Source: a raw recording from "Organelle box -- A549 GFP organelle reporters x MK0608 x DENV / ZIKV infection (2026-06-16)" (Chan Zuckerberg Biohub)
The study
Live A549 human lung adenocarcinoma cells, each well carrying one GFP organelle marker and one mCherry virus reporter, are filmed with or without dengue or Zika virus, and with MK-0608 (blocks viral genome replication) or its solvent DMSO.

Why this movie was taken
It is one field of the uninfected, DMSO (vehicle) control, well A2, one of 9 fields; fields may overlap and are not independent replicates. Top left: GFP-TOMM20 (mitochondrial outer membrane), maximum projection that may not span the whole cell depth. Top right: label-free phase, one plane. Bottom left: mCherry pAL40, a dengue infection sensor; from general knowledge, not the record, such sensors sit in the endoplasmic reticulum and move to the nucleus once cut by viral protease. Bottom right: merge, GFP green, mCherry magenta. Spinning-disk confocal, 0.353 µm per pixel. Only 4 frames, at 0, 6, 12 and 18 h after the first, so cells can move, divide or detach unseen. Fluorescence is reduced in size, with gamma 0.7 and fixed contrast; bright parts can saturate. Bleaching, drift and focus are uncorrected.

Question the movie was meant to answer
Without virus or drug, how do the mitochondria, the sensor signal and the cells look over 18 h, as a baseline for the other conditions?

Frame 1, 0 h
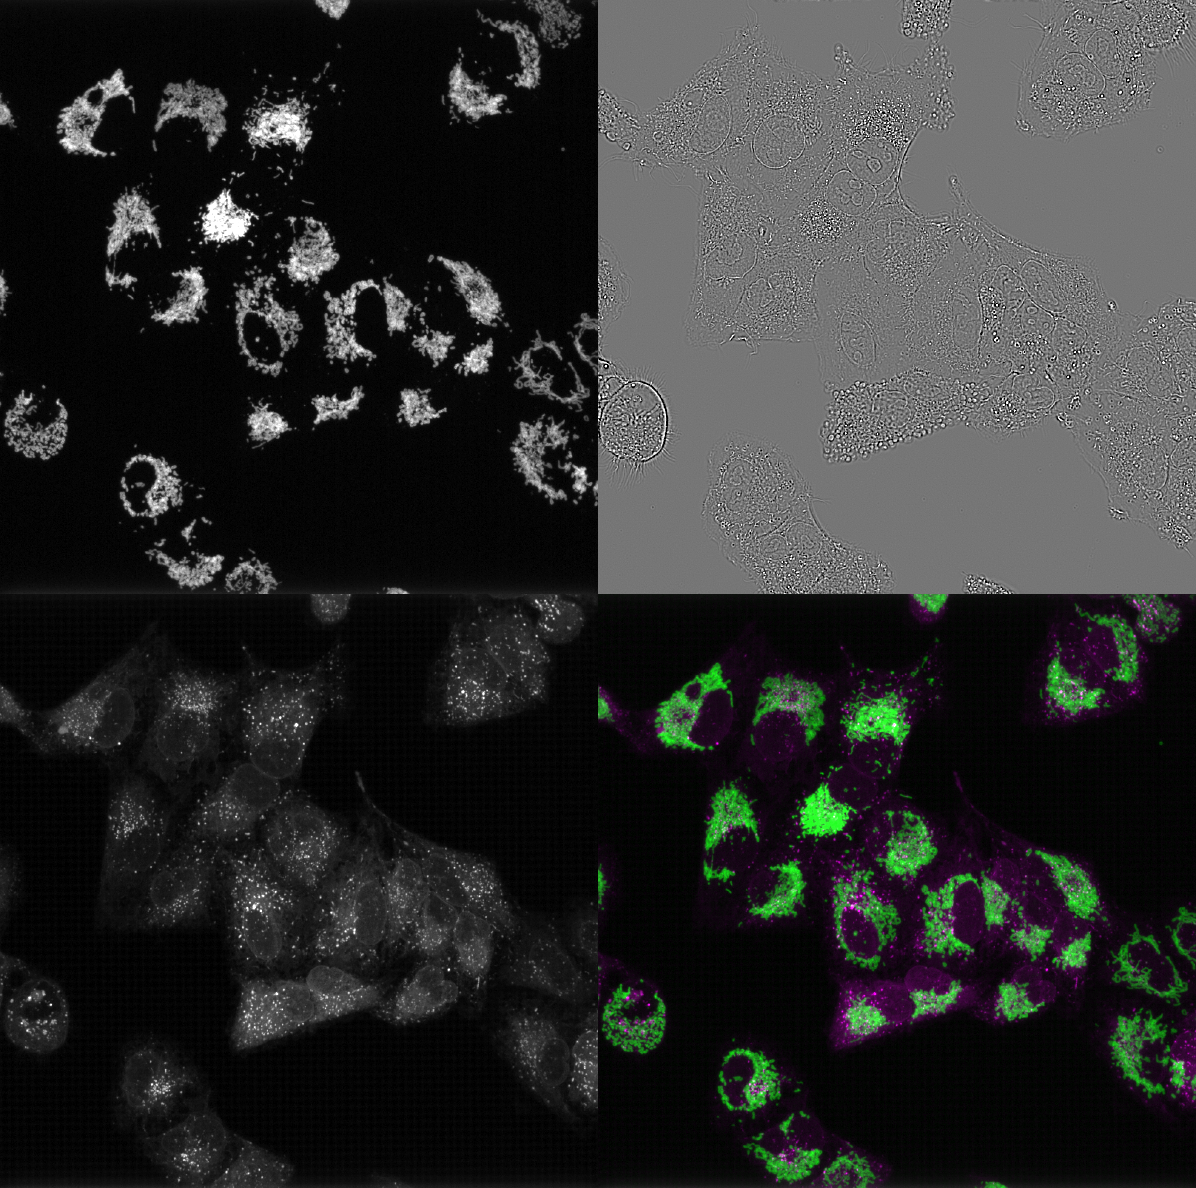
These A549 lung epithelial cells carry two reporters. GFP-TOMM20 sits in the mitochondrial outer membrane, where the native protein helps receive imported proteins, and so outlines a network that normally fuses, divides and travels along microtubules. The mCherry sensor, in general, is held at the endoplasmic reticulum until dengue protease cuts it, after which mCherry enters the nucleus. With only DMSO and no virus, this field shows how much both signals vary on their own.

At the start, the cells form subconfluent islands covering a little over half the field, with open space to spread into. Most gather short rods and tubules of mitochondria beside the nucleus, often on one side, while some ring it and a few mitochondria lie scattered outward; the clustering probably follows microtubules converging near the centrosome. TOMM20 brightness differs between neighbours, probably through unequal expression or cell thickness. One cell, across open ground from the central island, is round with a strong phase boundary and fine fibres radiating from its edge. Its short mitochondria and large sensor puncta surround a dark zone without a clear nuclear rim, so it may be in mitosis, though weak attachment is not excluded.

The sensor fills the cytoplasm faintly, traces some nuclear rims and forms many bright puncta, possibly lysosomes retaining degradation-resistant mCherry. Some nuclei are as bright as the surrounding cytoplasm, or brighter where the cytoplasm is thin, so modest nuclear signal exists without infection.

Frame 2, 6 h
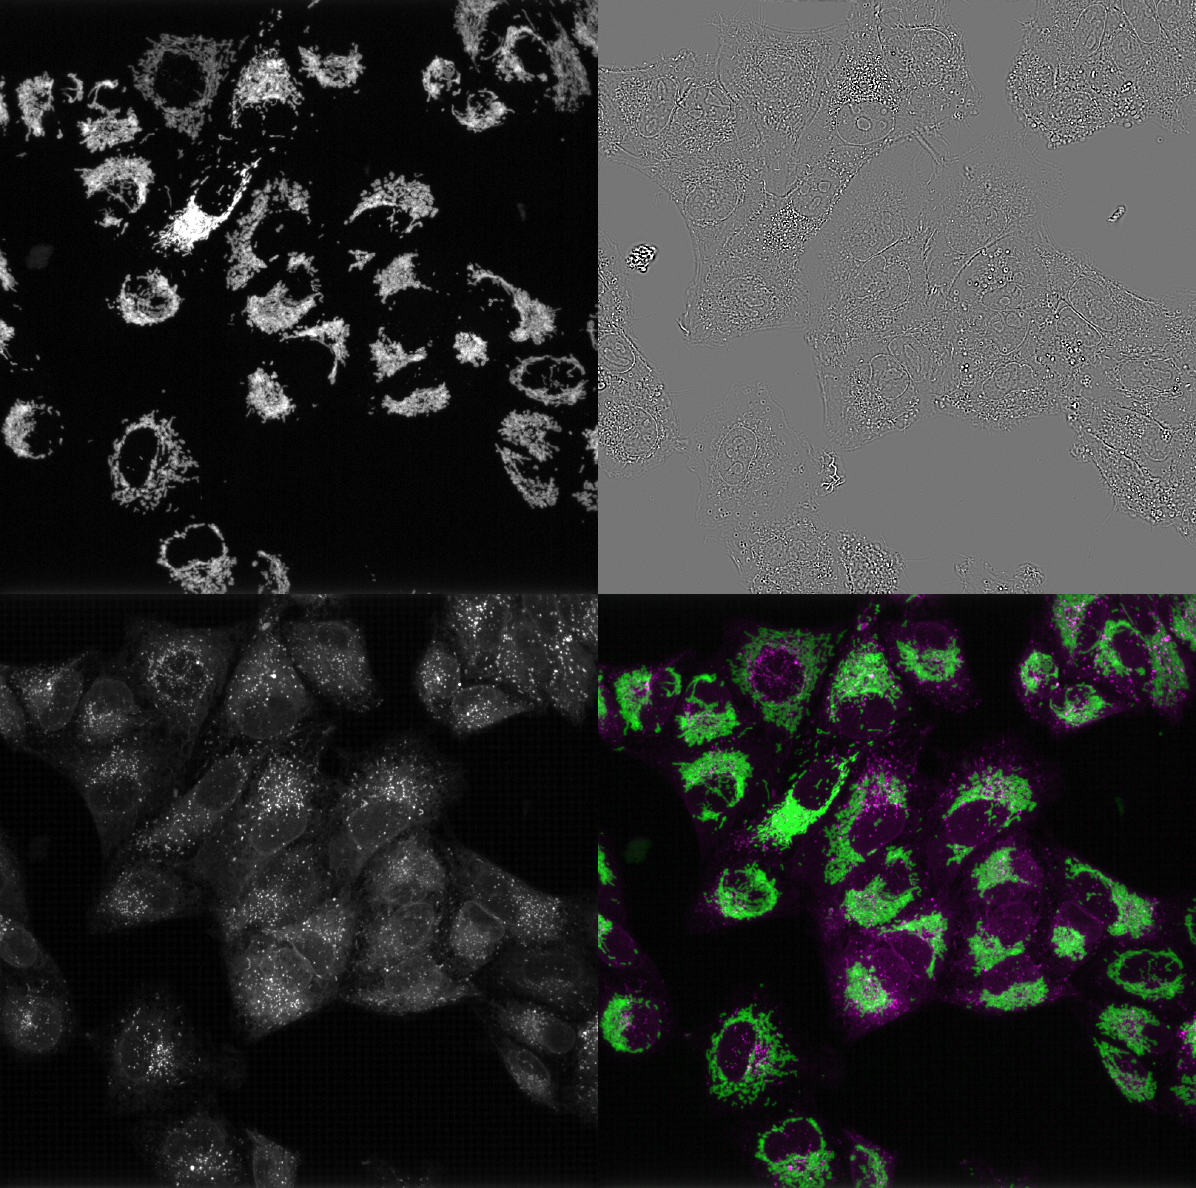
The cells have moved and reshaped while staying in cohesive islands, which now cover about two thirds of the field, as expected of healthy A549 cells crawling and trading neighbours. With six unseen hours, most cannot be matched one to one. The cell with by far the strongest TOMM20 is probably the same one: it is now elongated, and its mitochondria, compact beside the nucleus before, also run along the nuclear flanks. A dim cell at the island's upper edge, possibly the dim one with a mitochondrial cap at 0 h, now has tubules encircling a wide clear centre. The crisp nuclear outline and sensor rim seen in the earlier cell are missing here, and puncta ring and overlie the centre, so it may be preparing to divide; a change of shape or focal depth could look similar. The network elsewhere remains short tubules, without general fragmentation.

The rounded cell is gone, and flat cells occupy that area; it may have spread, divided or moved. Small neighbouring cells in the upper-right group could be daughters, though migration would also explain them. Small granular clumps on open ground may be remnants of dead cells.

The sensor still marks cytoplasm, nuclear rims and puncta, with no strong nuclear accumulation, as expected without viral protease.

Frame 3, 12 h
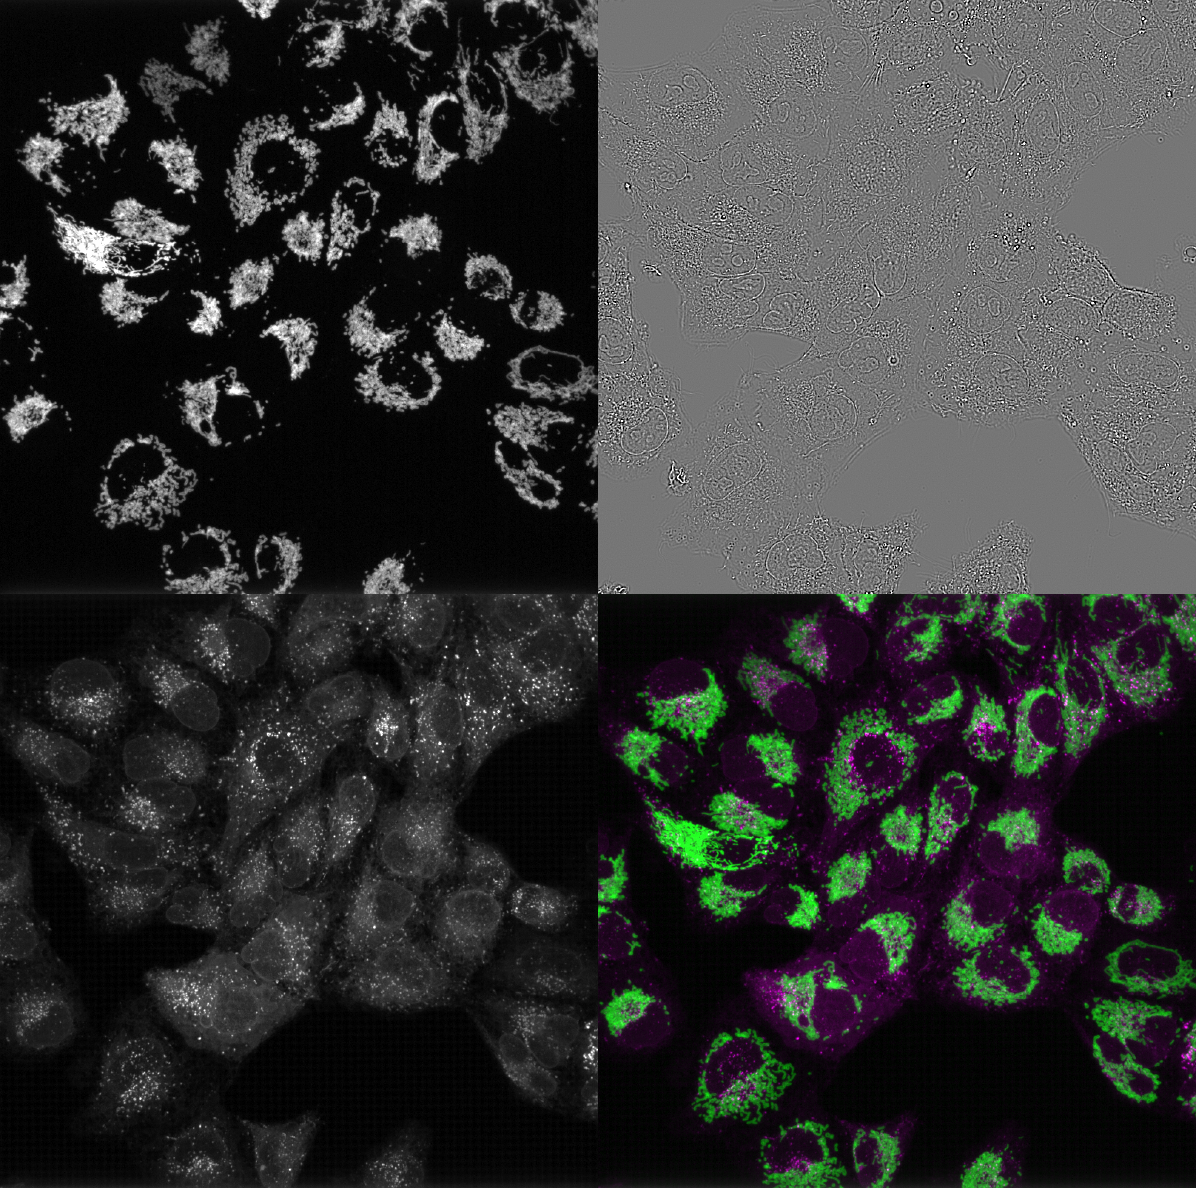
The uninfected culture is probably still both growing and migrating. The central island and the upper-right group, separated by open ground at 6 h, now form a continuous sheet, and cells cover about three quarters of the field. More nuclei are in view, so division is likely, though migration into the field would add cells too. One large central cell is probably entering mitosis: its mitochondria are short, separate pieces around a round central zone, where phase shows coarse granules in place of nucleoli and the sensor shows puncta but no smooth nuclear rim. Chromatin is unlabelled, so this remains an inference. Two compact, adjacent cells beside the right-hand gap, similar in TOMM20, could be recent daughters. Two neighbours with similarly weak TOMM20 near the upper edge may be daughters of the single dim cell there earlier, since daughters inherit similar reporter levels, but no cell is caught separating.

The strongest TOMM20 cell, probably the same one, has moved outward, and its tubules now surround its nucleus. Most neighbours keep one-sided clusters.

Sensor puncta often gather beside the same nuclear face as the mitochondria. Several nuclei match their cytoplasm, and a few are about twice as bright as the thin cytoplasm outside them, but their absolute signal stays low and none fills strongly, giving no sign of sensor cleavage.

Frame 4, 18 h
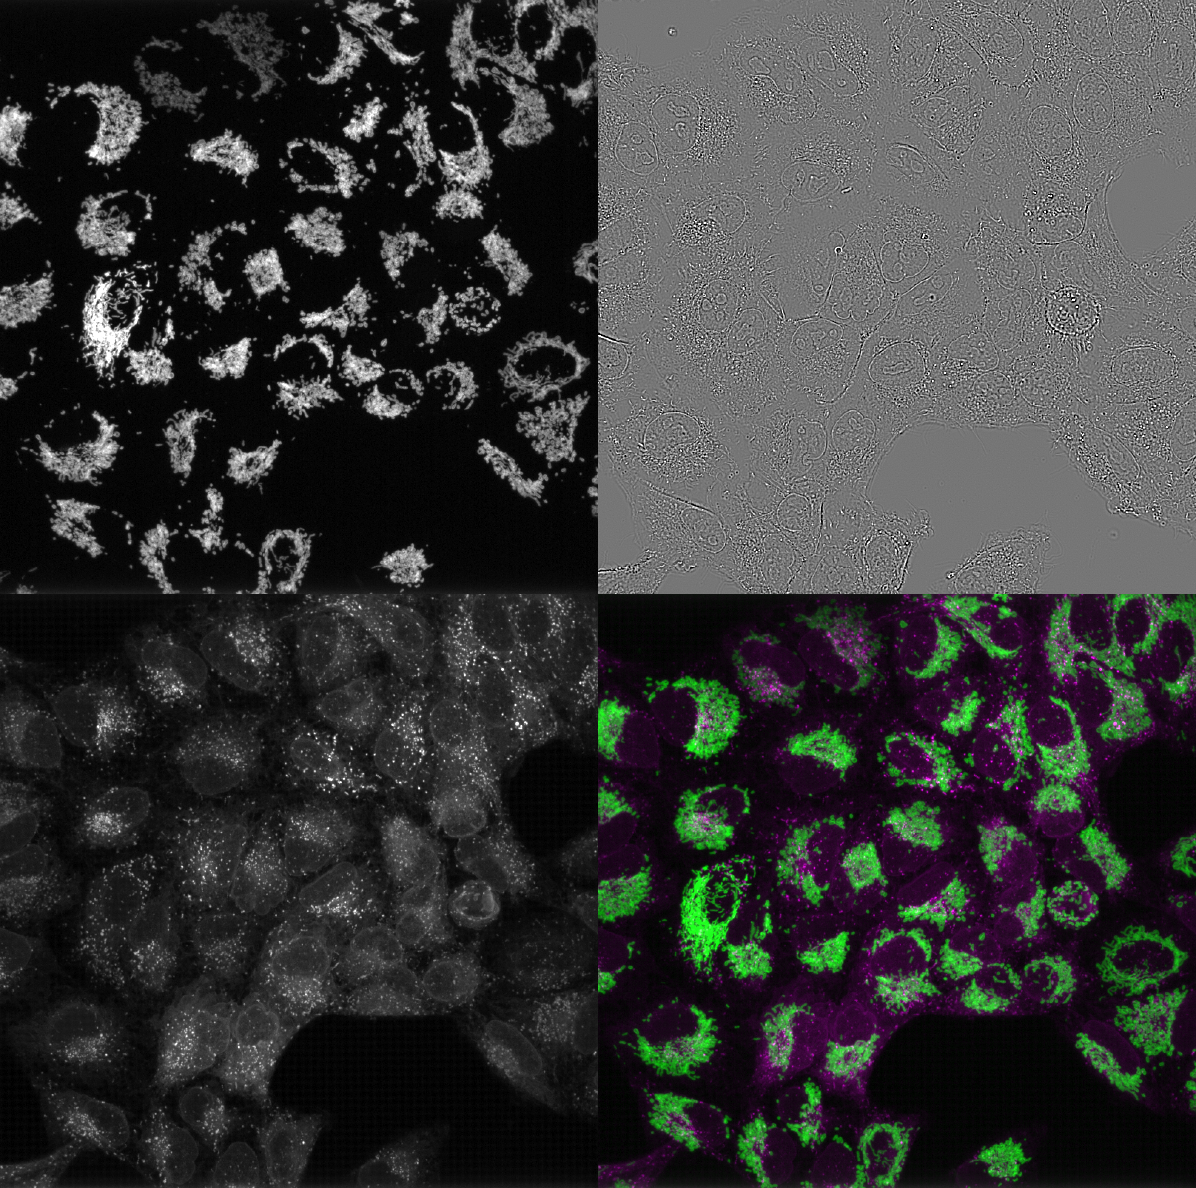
The culture keeps closing its open ground: the cells to the left and below have joined the central sheet, the gaps to the right and below have shrunk, and cells now cover about 85% of the field. More nuclei are again in view, which fits continued division plus spreading and migration, without separating them.

One cell at the right of the sheet has rounded up, with a sharp phase boundary and TOMM20 broken into separate short pieces spread through the cell. Mitosis is likely, since CDK1 is known to promote Drp1-driven mitochondrial fission (PMC8595210), which helps both daughters inherit mitochondria. The sensor fits this too: it forms bright curved sheets around the cell's centre, probably rearranged endoplasmic reticulum, and should not be read as cleavage. No chromosomes are labelled, so early death or detachment remains possible.

Flat cells keep perinuclear clusters, some of tubules and others of short, rounded pieces, with no clear shift across the field. The brightest cell, probably the same one, now has a dense cap with filaments across its nucleus. The two dim cells persist with similarly weak TOMM20, mildly supporting sisterhood.

Sensor puncta and nuclear rims remain. Some nuclei outshine the thin cytoplasm around them, but no flat cell's nucleus fills strongly, so this baseline stays free of an infection-like signal through 18 h.

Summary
Uninfected A549 cells keep their mitochondria as a flexible network that follows cell shape, probably along microtubules, while the culture grows and spreads. At 0 h the cells form islands covering a little over half the field, most with TOMM20-marked rods and tubules gathered beside the nucleus and some with a ring around it. By 6 h they have moved and reshaped, and the rounded cell across from the central island is gone. By 12 h the central and upper-right groups have joined, and by 18 h one sheet covers about 85% of the field. More nuclei are in view at 12 and 18 h, which fits division plus migration. No cell is caught separating, but a large cell at 12 h, with short mitochondria around a granular centre lacking nucleoli, is probably entering mitosis, and a round cell at 18 h with separated mitochondrial pieces is probably in it.

The virus sensor, presumably held at the endoplasmic reticulum, stays in the cytoplasm, nuclear rims and puncta. No flat cell shows strong nuclear filling, as expected without viral protease to cut it.

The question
The movie answers partly. All four frames show the baseline: perinuclear mitochondria, from tubules to short pieces, varied in layout and brightness, with no clear population-wide fragmentation. Part of that variety is probably mitotic, so ringed or fragmented mitochondria in single cells need no virus. The sensor is faint in the cytoplasm with bright puncta. Nuclei often match their cytoplasm and can be two to three times brighter than thin cytoplasm nearby, so absolute nuclear signal is a safer infection call than the ratio alone. In a dengue-infected DMSO field filmed the same way, clearly filled nuclei were about four to five times the baseline median at 12 and 18 h and the cytoplasmic signal was mostly lost; at 6 h the ranges still overlapped. The cells mostly stay attached and increasingly fill the field. Rounded cells at 0 and 18 h show that occasional rounding needs no virus. Six-hour gaps hide divisions, deaths and mitochondrial dynamics, and one field cannot give the variation between wells or the effect of DMSO itself.

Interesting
1. Sensor puncta share a perinuclear region with the mitochondria in all four frames. They may be lysosomes gathered near the centrosome and retaining mCherry, which is known to persist in lysosomes (PMC3931630). Puncta also remain in infected cells whose cytoplasmic sensor has gone, so they are probably not simply uncut sensor in the endoplasmic reticulum. The arrangement is clear, but their identity is a guess. LAMP1 and pericentrin labelling, then nocodazole, would test it.

2. Several cells, especially at island edges, are packed with round phase-contrast granules at 0 and 6 h. Bright granule-like spots per cell area fall by about half by 18 h, and fall similarly in two other fields of this well. They could be lipid droplets, lamellar bodies or vacuoles being used up or diluted as cells spread. Confidence is moderate for the decline and low for its cause, because a single phase plane is sensitive to focus and cell thickness. BODIPY or LysoTracker with phase z-stacks would test it.

3. TOMM20 brightness seems to persist in individual cells: one very bright cell is probably the same throughout, and two similarly dim neighbours at 12 and 18 h may be daughters of one dim cell at 6 h. Expression could therefore be inherited, or the bright cell could be delayed in dividing; confidence is moderate for persistence and low for delay. Imaging every 10 minutes with a nuclear marker would establish lineages, and comparison with unlabelled cells would show whether high GFP-TOMM20 alters mitochondria.

